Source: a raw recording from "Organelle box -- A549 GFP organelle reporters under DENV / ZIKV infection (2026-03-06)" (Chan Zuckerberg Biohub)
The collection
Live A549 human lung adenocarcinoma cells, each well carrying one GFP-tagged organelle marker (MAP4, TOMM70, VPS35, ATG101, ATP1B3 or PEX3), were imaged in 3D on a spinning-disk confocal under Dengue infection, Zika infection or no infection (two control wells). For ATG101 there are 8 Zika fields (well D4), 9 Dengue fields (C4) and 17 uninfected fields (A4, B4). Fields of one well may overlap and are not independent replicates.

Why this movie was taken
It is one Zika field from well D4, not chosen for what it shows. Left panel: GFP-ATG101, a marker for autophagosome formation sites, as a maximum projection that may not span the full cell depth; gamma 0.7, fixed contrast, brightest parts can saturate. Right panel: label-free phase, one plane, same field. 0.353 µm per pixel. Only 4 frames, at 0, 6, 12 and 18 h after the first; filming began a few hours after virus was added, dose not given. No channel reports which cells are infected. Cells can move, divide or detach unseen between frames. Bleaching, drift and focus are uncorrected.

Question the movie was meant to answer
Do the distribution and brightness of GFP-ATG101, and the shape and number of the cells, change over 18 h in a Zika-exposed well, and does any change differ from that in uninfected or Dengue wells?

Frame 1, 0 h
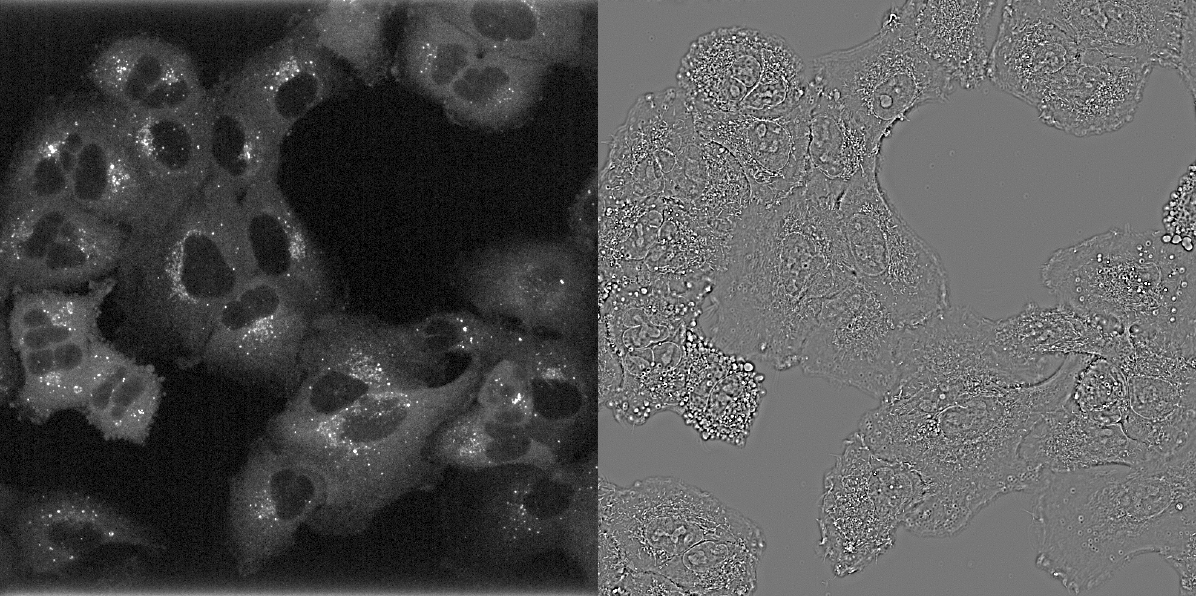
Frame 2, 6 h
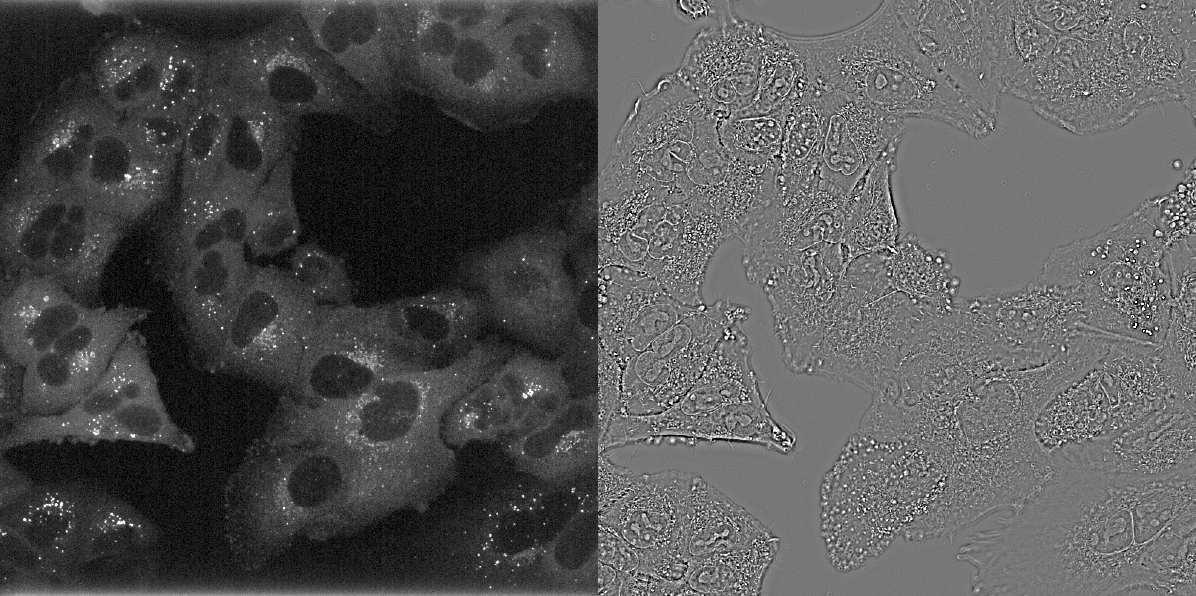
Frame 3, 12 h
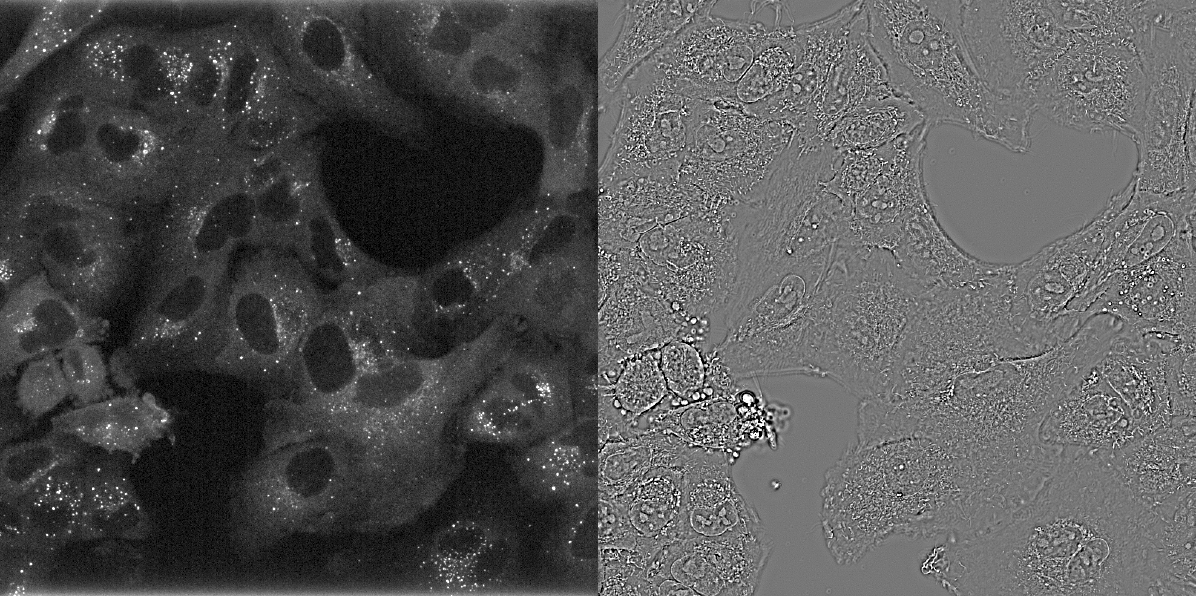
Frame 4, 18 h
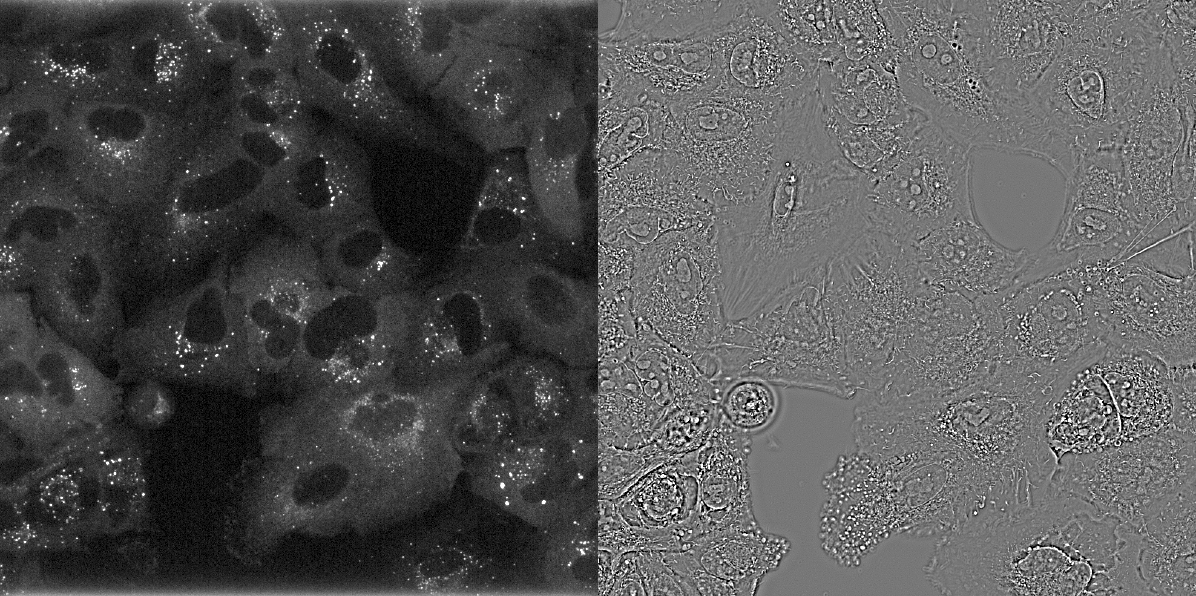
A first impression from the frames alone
ATG101 puncta ring a dim juxtanuclear zone, and one nucleus is indented around it. At 18 h ATG101 puncta border a rounded, dimmer zone beside the nucleus in two touching cells, and the large nucleus of one is concave toward it. I cannot see a comparably clear ring in these central cells earlier. From other work, Zika can gather ER into a juxtanuclear compartment that bends the nucleus. If this is that compartment, ATG101 would lie at its border and be excluded from its core, so autophagy initiation could be confined to the edge of the replication ER. A Golgi–centrosome region, a large vacuole or a lobed nucleus seen obliquely fits as well.

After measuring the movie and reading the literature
Autophagy dots ring patches in Zika-exposed cells
Eighteen hours into filming, about one in ten clusters of autophagy-start dots in one Zika-exposed well (10 of 94) ringed a dimmer patch of cell interior, against none of 64 in two uninfected wells, but this well already differed slightly at the start and nothing shows that the patch is viral.

Viral antigen, ER or Golgi labels, z-stacks and a second Zika well are all missing, so what follows concerns a pattern, not its cause.

Autophagosome-initiation sites, marked by GFP-ATG101, cluster beside the nucleus in every field viewed. The first reader saw two touching cells at 18 h with puncta ringing a dim zone. One of two is a ring: in the lobed-nucleus cell puncta nearly encircle a core 7-9 µm wide, at about 90% of cytoplasmic brightness and with some puncta inside. In the large-nucleus cell the puncta form a one-sided cap; the nuclear bay is visible, but its segmentation is unreliable. A maximum projection mixes depths, so puncta above and below could make an apparent ring, and a nuclear lobe could make the second dim zone.

The ring repeats. Scored with labels hidden at 18 h, definite rings were 10 of 94 Zika clusters in three fields, 0 of 64 uninfected and 1 of 28 Dengue; without the main movie, 8 of 60 and 0 of 64. None of 144 clusters shown at 0 h was definite. An automated ring contrast that flags the clear example gave at least 0.25 in 41 of 94 Zika and 10 of 64 uninfected clusters at 18 h, against 14 of 72 and 9 of 49 at 0 h. The 18 h difference survived adjustment for puncta number, area and contrast.

Several results go against a viral reading. The Zika well was slightly offset at 0 h, and its adjusted effect then was not clearly smaller than at 18 h. Zika and Dengue do not differ. Hand-scored definite rings did not differ at 12 h, 1 of 55 and 1 of 27. A permutation test found no excess hollowness, though it also missed the visible ring; its dim-core version was not significant and drew its excess from the main movie. I had viewed the fields before scoring, and clusters within one well are not independent. Irregular nuclei are common in uninfected fields too.

Zika is known to build a juxtanuclear, often toroidal ER compartment beside a bean-shaped nucleus by 24 h (PMC8699624; also PMC10754076, a check, and PMC13517270). That fits in place and timing. An ordinary Golgi-centrosome region in a well with brighter puncta fits about as well. What would be new is ATG101's position around the compartment; its confinement there is inference. The deciding test is NS3 or dsRNA with ER, Golgi and centrosome stains in z-stacks, scored blind across wells.

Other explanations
1. Ordinary Golgi-centrosome region, with a well-to-well or cell-state difference in ATG101 puncta and no viral role, about 40%, equal to the best explanation. For: juxtanuclear clusters in every field; offset already at 0 h; 1 uninfected and 1 Dengue definite ring at 12 h; permutation null. Against: uninfected ring contrast stays flat (9/49 to 10/64) while Zika rises (14/72 to 41/94).

2. Out-of-plane nuclear lobe or overlapping cells in the projection, about 15%, most plausible for zone B. For: intermediate brightness, irregular nuclei. Against: zone A is near cytoplasmic brightness and granular in phase.

3. Vacuole, about 3%. Against: no phase boundary; zone A core near cytoplasm brightness.

4. More or brighter puncta making rings easier to see: real in the Zika well (18 h median 12 and 10 puncta per cluster, p=0.007; contrast p<0.0001). Adjustment leaves an effect at 18 h, but matching is thin: in the 10-13 puncta bin definite rings were 2/29 and 0/24; the richer bins hold only 7 uninfected clusters.

5. Nuclear indentation as a Zika effect: not supported. Objects with solidity below 0.9 at 18 h were 43-46% in Zika, 36-37% in uninfected, 48% in Dengue fields, with imperfect masks. Concavity facing a ringed zone was not counted.

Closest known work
Nearest: PMC8699624, opened, passages read. Zika reorganises ER in SNB19 cells into a juxtanuclear viroplasm, mature in 79% of infected cells at 24 h and toroidal in 60%, beside a concave bean-like nucleus; Golgi and centrosome associate; DENV is similar but slower. Same: place, shape, approximate timing, nuclear bend. Differs: stained for virus and ER, another cell line. Left as possibly new: where ATG101 lies relative to it.

PMC13517270, opened, passages read: compartment round the centrosome, Golgi on its surface or core; of the viruses compared, only MR766 Zika consistently formed a discrete toroid, and the strain here is not given. A search of the text for autophagy and ATG gave no relevant passage.

PMC10754076, opened, passages read: live ER imaging in HeLa; Zika ER clusters converge into perinuclear compartments from about 16 h; no autophagy marker in the passages read.

Not opened, abstracts only: PMC7708840, dense central ER matrix in Zika infection; PMC4987534, ULK1-complex puncta arise at ER regions with ATG9 vesicles; PMC5977252, Zika increases LC3 dots in endothelial cells, no relation to the compartment in the abstract.

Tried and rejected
A template ring detector fired 31-156 times per frame in all conditions. Nuclear segmentation included gaps and zone B. The permutation hollow score and its dim-core version did not support a Zika excess; the first also missed zone A. Ring contrast was added afterwards, with its 0.25 cut chosen before seeing group results; it flags zone A (0.40) but not zone B (0.02). Gamma was undone before intensities were compared. Capping brightness kept the 18 h difference, so saturation or bright puncta alone do not explain it. Projection artefact could not be tested.

